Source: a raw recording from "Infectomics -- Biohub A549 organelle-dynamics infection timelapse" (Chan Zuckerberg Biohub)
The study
Live human lung adenocarcinoma cells (A549) carrying a fluorescent organelle reporter are imaged over time by combined label-free and light-sheet microscopy, uninfected or exposed to Zika or dengue virus. The collection pairs organelle, infection-sensor and label-free channels.

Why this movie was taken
It is one of 12 dengue fields (MOI 5, wells B2 and C4) with this marker; 12 uninfected fields serve as controls. Top panel: fluorescence, green = TOMM20 (mitochondria), magenta = mCherry viral infection sensor. From general knowledge, not the record, such sensors are anchored in the endoplasmic reticulum and are designed to move into the nucleus if the viral protease cuts them. Bottom panel: label-free phase, same field, one plane. 33 frames, 28.3 min apart, from 3.5 to 18.58 h after infection (taking the archive's time as that of the first frame); 0.178 µm per pixel. Fluorescence is a projection that may not span the whole cell depth, shown at gamma 0.7 with fixed contrast; bright parts can saturate. Bleaching, drift and focus are uncorrected. Fields of one well may overlap. The field was not chosen for what it shows.

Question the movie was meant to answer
Do sensor signal, mitochondria and cell appearance change over these hours after dengue virus is added, and if so when and in which cells?

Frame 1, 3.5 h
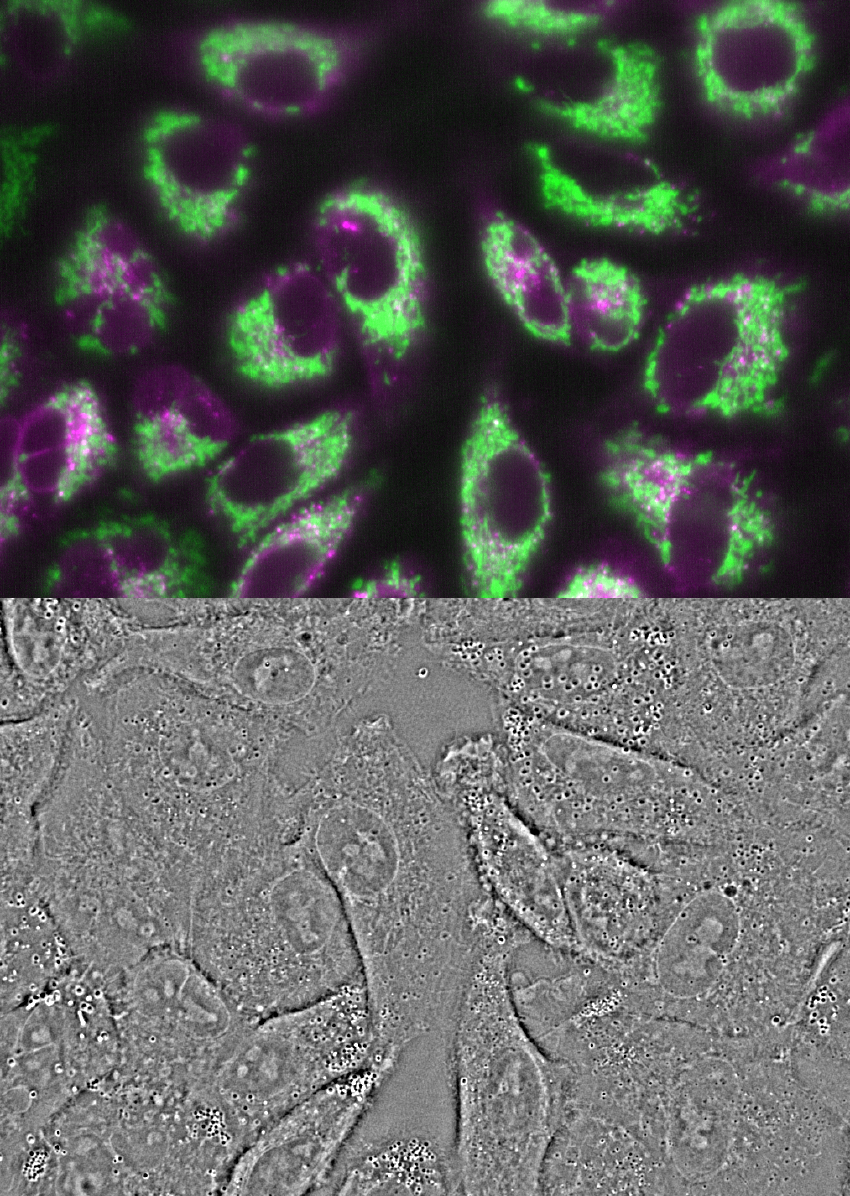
These are A549 lung epithelial cells in a nearly confluent layer, filmed just as dengue virus would be starting its work. TOMM20, an import receptor on the mitochondrial outer membrane, shows the network that makes ATP and also hosts MAVS antiviral signalling. From other work, dengue enters by endocytosis, and its RNA is translated at the ER into a polyprotein that NS2B-NS3 protease helps cut. If the sensor works as designed, that protease would also release mCherry from the ER into the nucleus, so nuclear mCherry would report viral translation rather than mere entry. Dengue proteins can also alter mitochondrial fission and fusion.

At 3.5 h the cells look healthy. They are spread, with smooth nuclear outlines and clear nucleoli, and mitochondria crowd around the nucleus as dense rings or one-sided crescents, too packed to judge the length of most of them. No nucleus stands out as filled with mCherry. Sensor signal is faint across cells, with brighter juxtanuclear spots in some, perhaps sensor in Golgi or lysosomes. The weak haze over several nuclei could be ER above or below them, or baseline leakage. Cells already differ in sensor level and in refractile granules, probably lipid droplets or other vesicles, so each must be judged against its own start.

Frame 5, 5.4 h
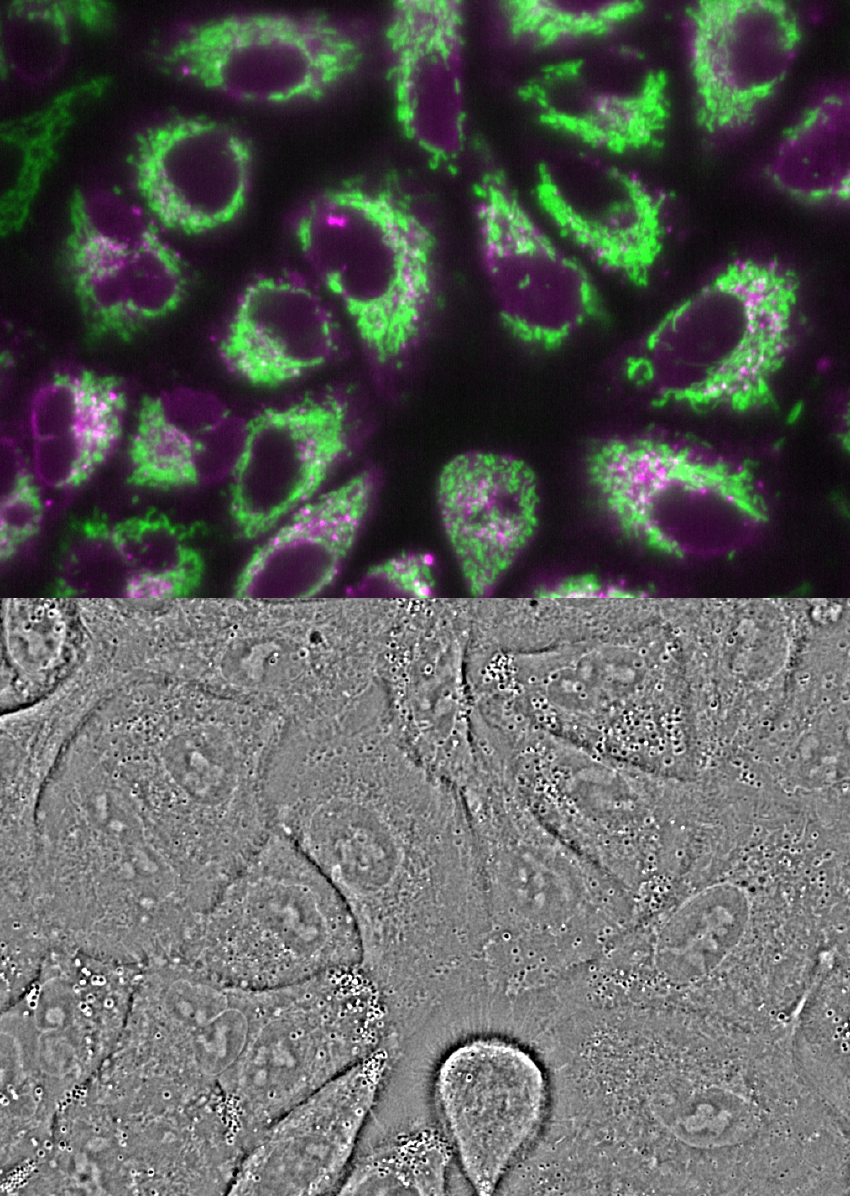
The epithelium is behaving like a growing, motile culture, with no clear sign yet of viral protease activity. The two small, thick neighbours seen at 3.5 h, probably sisters from a recent division, flatten and part: one crawls into the cell-free gap and the other spreads, so its nucleus and nucleoli become clear and its mitochondria thin out around the nucleus. The cells around the gap spread too, largely closing it.

The spindle-shaped cell below them does the opposite. It shortens by 4.9 h and is a thick, refractile teardrop by 5.4 h, with TOMM20 mitochondria scattered across where its nucleus had been a clear void. This is probably mitotic rounding, in which cortical tension rises and adhesions are released; detachment or early death could look similar, and division would settle it.

mCherry still fills no nucleus beyond its starting haze. The juxtanuclear spots persist, so they are poor evidence of infection.

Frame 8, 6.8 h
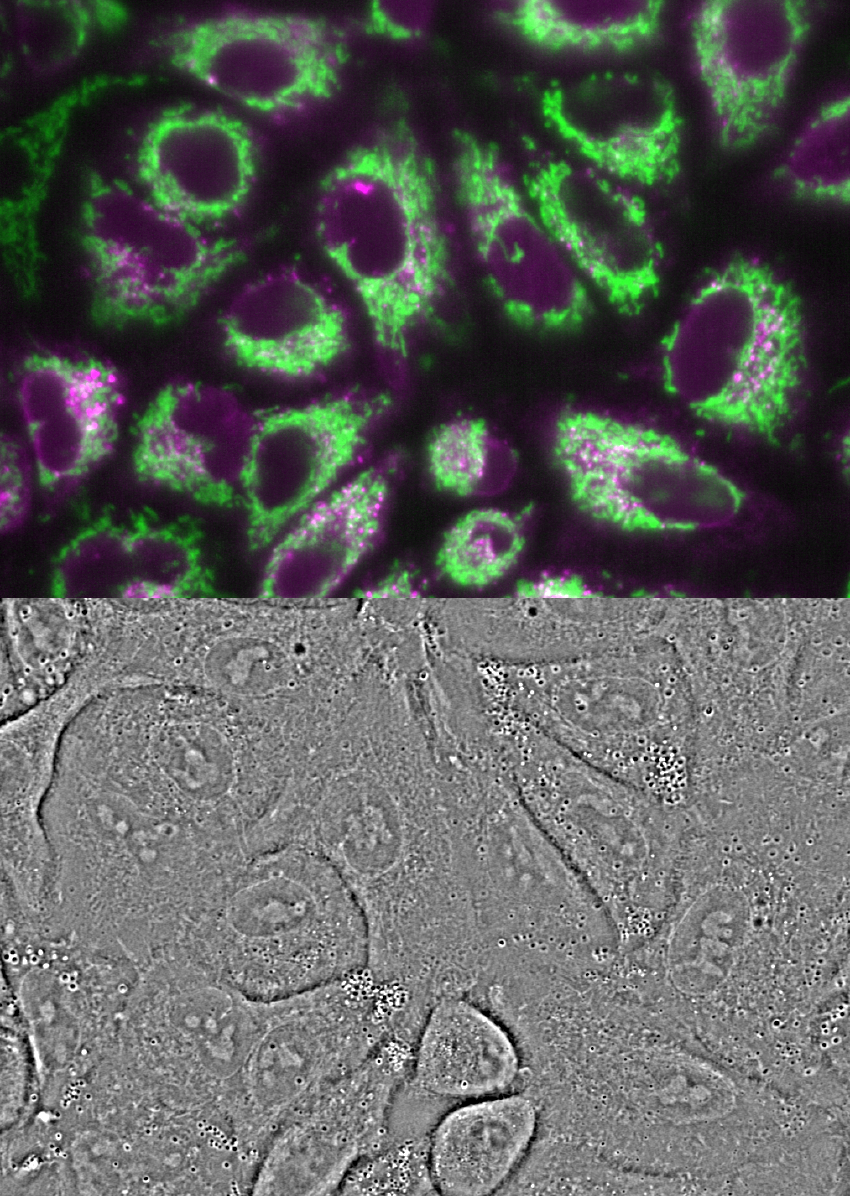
The rounded cell was in mitosis: by 5.9 h it has split into two similar-sized daughters, each inheriting a good share of the mitochondria, which settles the earlier doubt over detachment or death. In other cells, Drp1-driven fission before mitosis breaks up the network and helps share it out; the scattered, short TOMM20 profiles at 5.4 h fit that. Nuclear voids are opening among the mitochondria by 6.3 h. By 6.8 h both daughters are flattening, and one has its mitochondria packed to one side of its nucleus. That nucleus carries an mCherry haze, but in a small, thick cell this is weak evidence of cleavage, and sensor could also have mixed in while the envelope was open.

The narrow cell at the upper edge pulls its lower end back by 5.9 h and largely leaves the field, with fine strands, probably retraction fibres, behind it. Elsewhere nuclear mCherry does not clearly rise and mitochondria keep their arrangement, so infection remains undetected here, not excluded.

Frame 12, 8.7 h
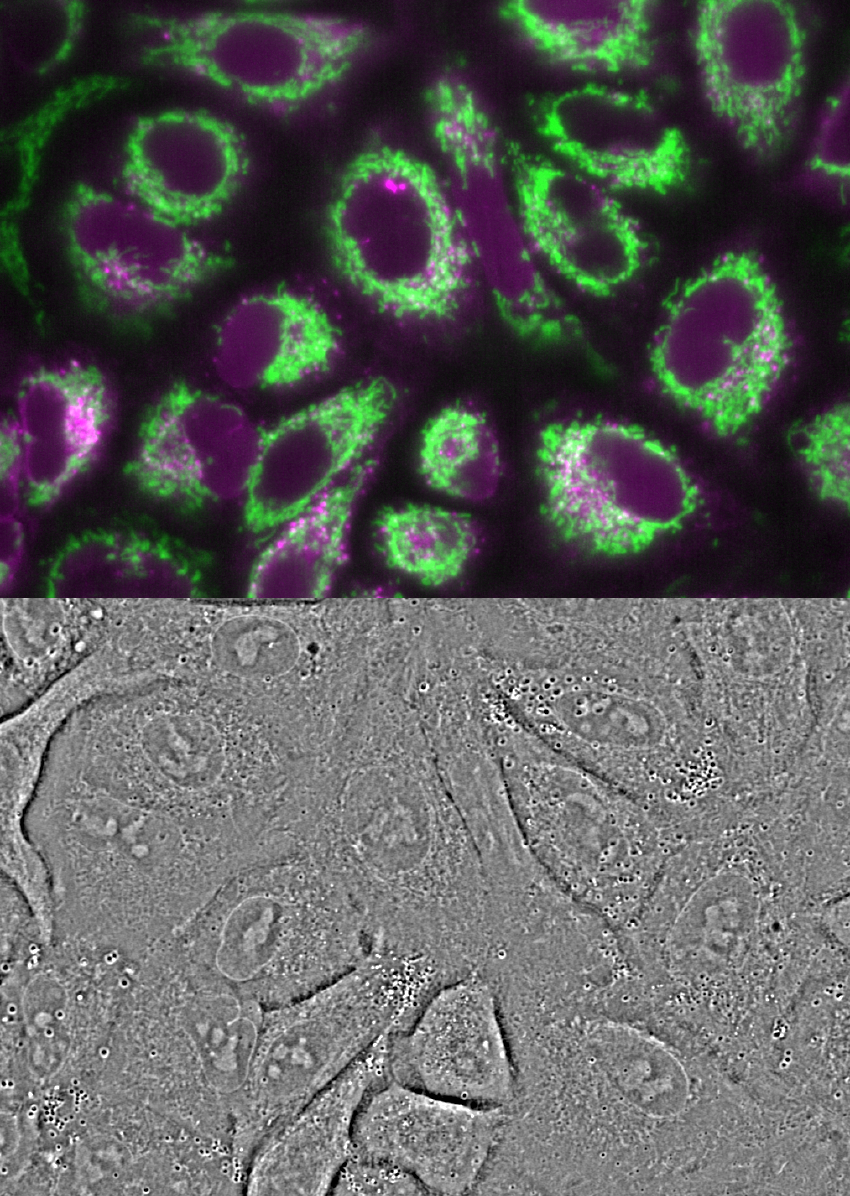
The layer is still mostly rearranging itself mechanically, but the sensor is probably starting to respond. Between about 7 and 8.7 h nuclear mCherry creeps up frame by frame, ending about 1.6 times above its 3.5 h level in two cells whose nuclei have not been squeezed: the large one on the right and the one with a one-sided mitochondrial crescent. The upper granule-rich cell barely changes. Uninfected fields show no such climb, and a similar ER-anchored dengue reporter began to move at about 8 h (PMC9640912), so early NS2B-NS3 cleavage is plausible, though nuclei remain dim.

The clearest shape change is in the cell wedged between the large central cell and its granule-rich neighbour. Its oval nucleus is drawn into a narrow rod by 8.7 h, with mitochondria gathered at its two ends and only thin tubules along its sides. Lateral squeezing or stretching as it crawls could both do this, so its own small mCherry rise is hard to read.

The two daughters become polygonal but stay thick-edged, with mitochondria around a small sensor-rich patch, probably the Golgi or centrosome region. The tapered cell to their right rounds its nucleus. I see no lasting network-wide fragmentation or collapse.

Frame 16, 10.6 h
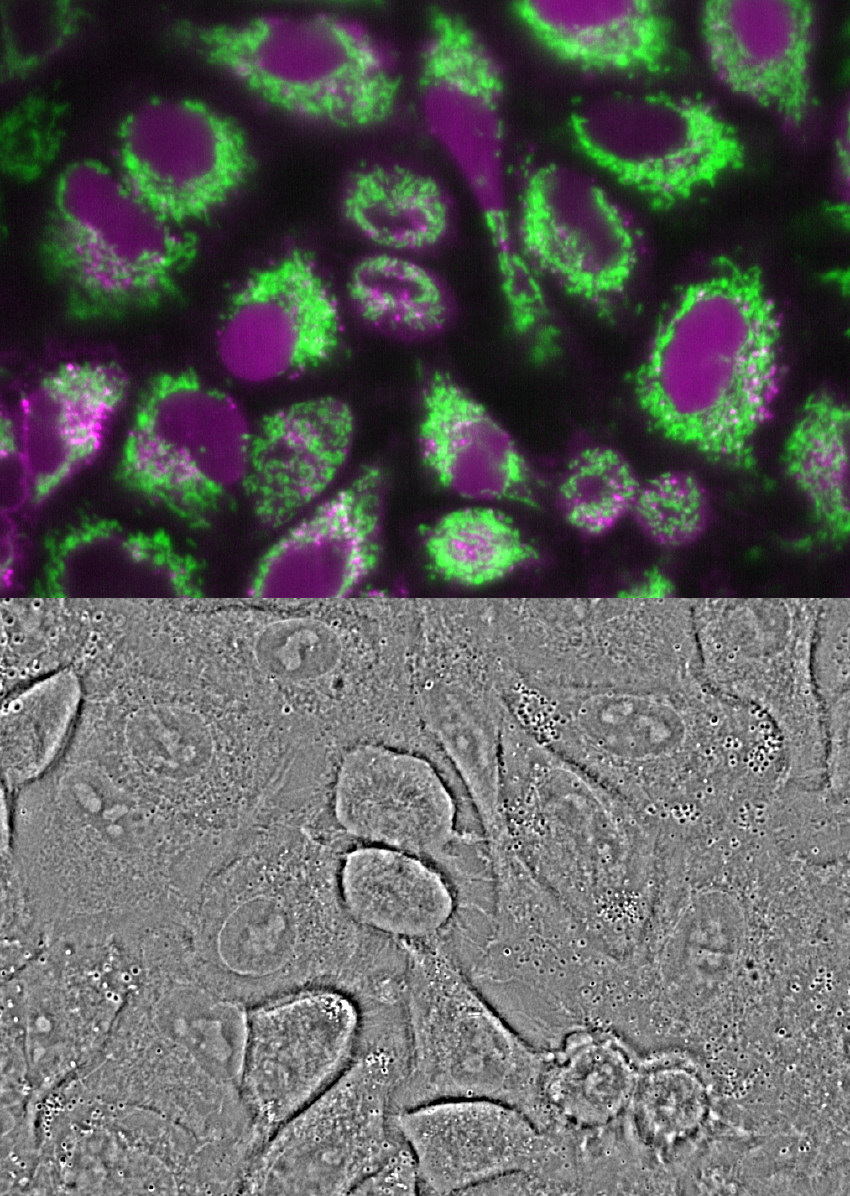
The sensor now shows a clear sign of probable viral protease activity. Nuclear mCherry has more than doubled since 8.7 h in the large undivided cell on the right, where the nucleus now outshines the cytoplasm, and has nearly doubled in the cell with the one-sided mitochondrial crescent; the squeezed cell and the one near the top also climb. The granule-rich neighbours stay dimmer, yet they too have about doubled from a low start, so their response looks late or weak rather than absent. In uninfected fields filmed the same way, nuclei stay dimmer than their cytoplasm, which argues against leakage or a general brightness change and favours cleavage by NS2B-NS3.

Division continues alongside. The large central cell rounds by 10.1 h and is two daughters by 10.6 h; its bright juxtanuclear spot breaks into puncta, as expected if it was Golgi-associated, and band-like voids in both daughters probably mark separating chromosomes. The tapered cell beside the thick pair contracts, its mitochondria invade the nuclear area, and it becomes two blebbing spheres. Cytokinesis is likeliest; respreading would argue against apoptosis. A cell on the pair's other side is rounding too, probably entering mitosis.

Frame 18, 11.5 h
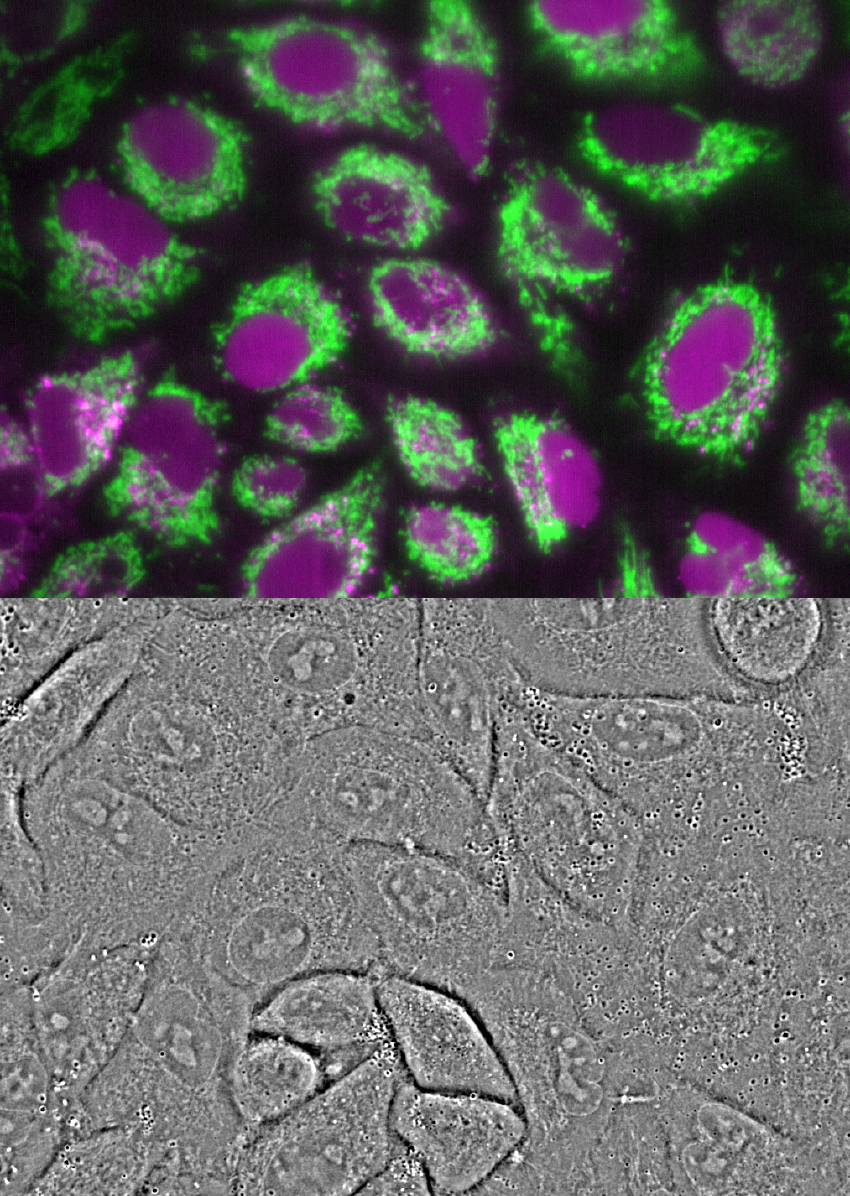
The nuclear sensor signal survives mitosis in some cells, which supports a soluble, nucleus-seeking mCherry pool. The blebbing spheres respread by 11.0 h with a thin phase-bright bridge between them, probably a midbody, so they were dividing rather than apoptotic. Both daughters have lobed nuclei already strongly filled with mCherry. So soon after the envelope reforms, this is more likely re-import of mCherry released before or during mitosis than a fresh burst of cleavage. The central daughters also flatten and regain nucleoli, yet their nuclei stay dimmer, so lineages differ, plausibly in cleaved sensor.

The rounding cell beside the thick pair forms two lobes at 11.0 h and two flattening daughters by 11.5 h. A dim cell at the lower-left edge also rounds at 11.0 h, and by 11.5 h a nucleus reforms there that is still dim, so division alone does not fill a nucleus. Another rounds at the upper right; its mitochondria and mCherry spread through the former nuclear area, as expected after envelope breakdown. Nuclear mCherry stays high in the large undivided cell and much lower in its granule-rich neighbours, although these have now risen to two to four times their start, without obvious mitochondrial collapse.

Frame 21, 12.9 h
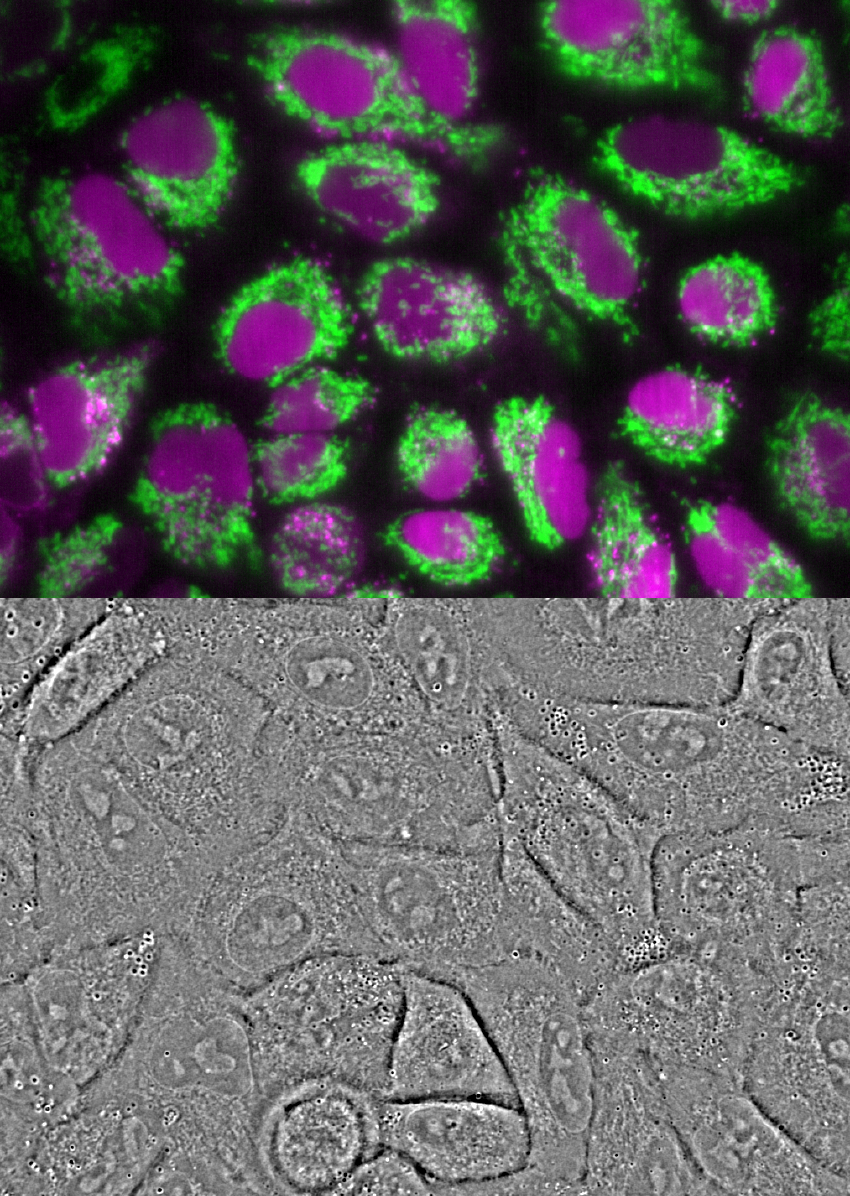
The large undivided cell that had been nuclear-bright now divides, showing directly that its mCherry pool is soluble and nucleus-seeking. By 12.0 h the cell contracts on fine retraction fibres, its nuclear mCherry disperses and its mitochondria scatter as short pieces, as expected after envelope breakdown. Two rounded daughters are present at 12.5 h, and by 12.9 h both have flattened and refilled their nuclei with mCherry while mitochondria regroup around them. Recovery within about half an hour favours re-import over new cleavage; their smaller, thicker nuclei may exaggerate the brightness.

The upper-right rounded cell also divided, and its fully visible daughter has a filled nucleus. A mCherry-positive cell at the bottom has rounded by 12.9 h, its signal now diffuse and punctate, probably entering mitosis.

Nuclear mCherry also strengthens in the thick polygonal pair and in the lower of the two granule-rich cells, whereas the upper granule-rich cell and the central daughters stay dimmer. Probable protease activity therefore has not stopped division, and interphase mitochondria show no collapse.

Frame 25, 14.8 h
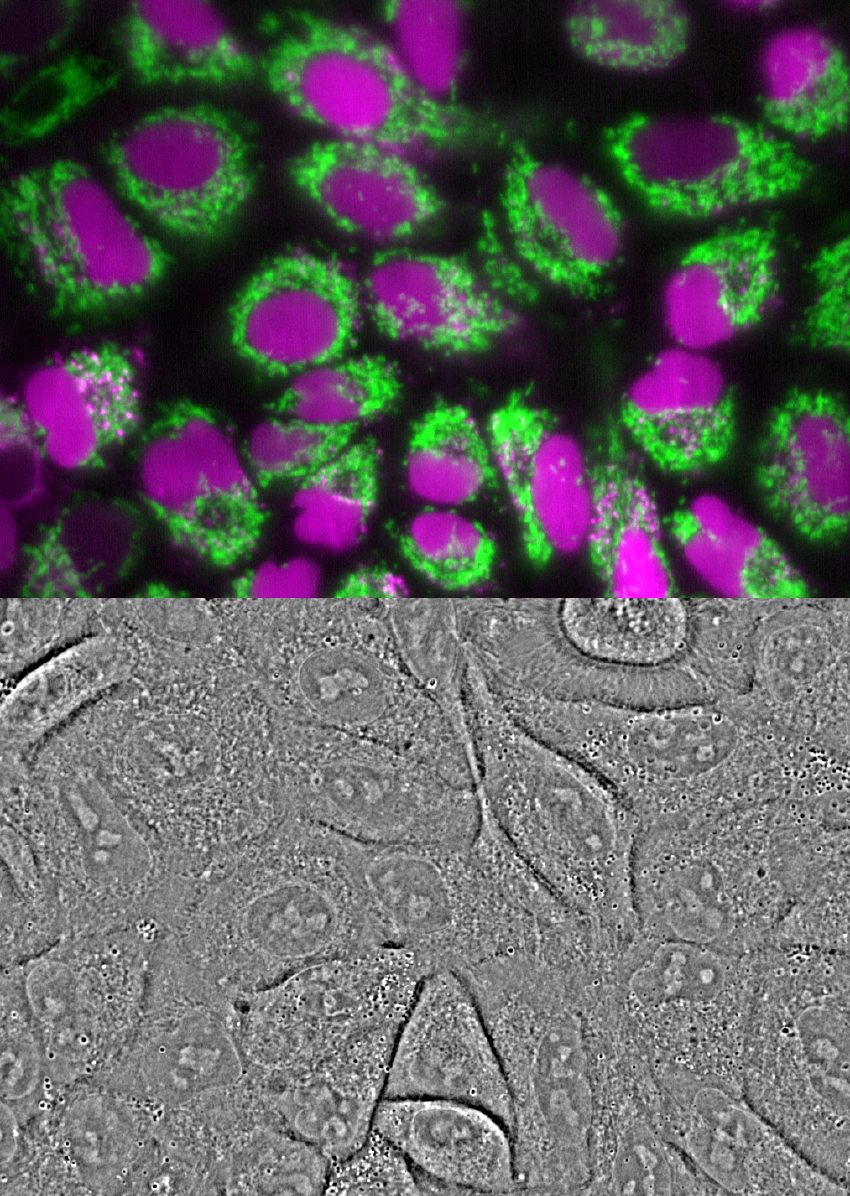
Cells with nuclear mCherry keep dividing. The rounded cell at the bottom becomes two spheres by 13.4 h; its daughters spread, and lobed nuclei have refilled strongly with mCherry by 14.3 to 14.8 h, confirming mitosis and again favouring re-import. At the top, a nuclear-bright cell rounds between 14.3 and 14.8 h, leaving a fan of retraction fibres; its mCherry disperses among scattered mitochondria, suggesting mitotic entry, though no division is visible yet.

The right-hand daughters of the earlier division polarise: their bright nuclei come to lie close together while mitochondria gather on the outer sides. Microtubule-based transport probably drives this.

Nuclear mCherry climbs by more than half in an undivided cell near the top, so mitotic mixing cannot explain every rise. It also climbs by a similar or larger share in the central daughters, hours after they divided, which suggests that cleavage continues in interphase. The upper granule-rich cell stays dim. Mitochondria remain extensive. A mitochondria-poor hollow beside one lower-left nucleus could be a Golgi-centrosome region or, more speculatively, virus-remodelled ER; these markers cannot tell.

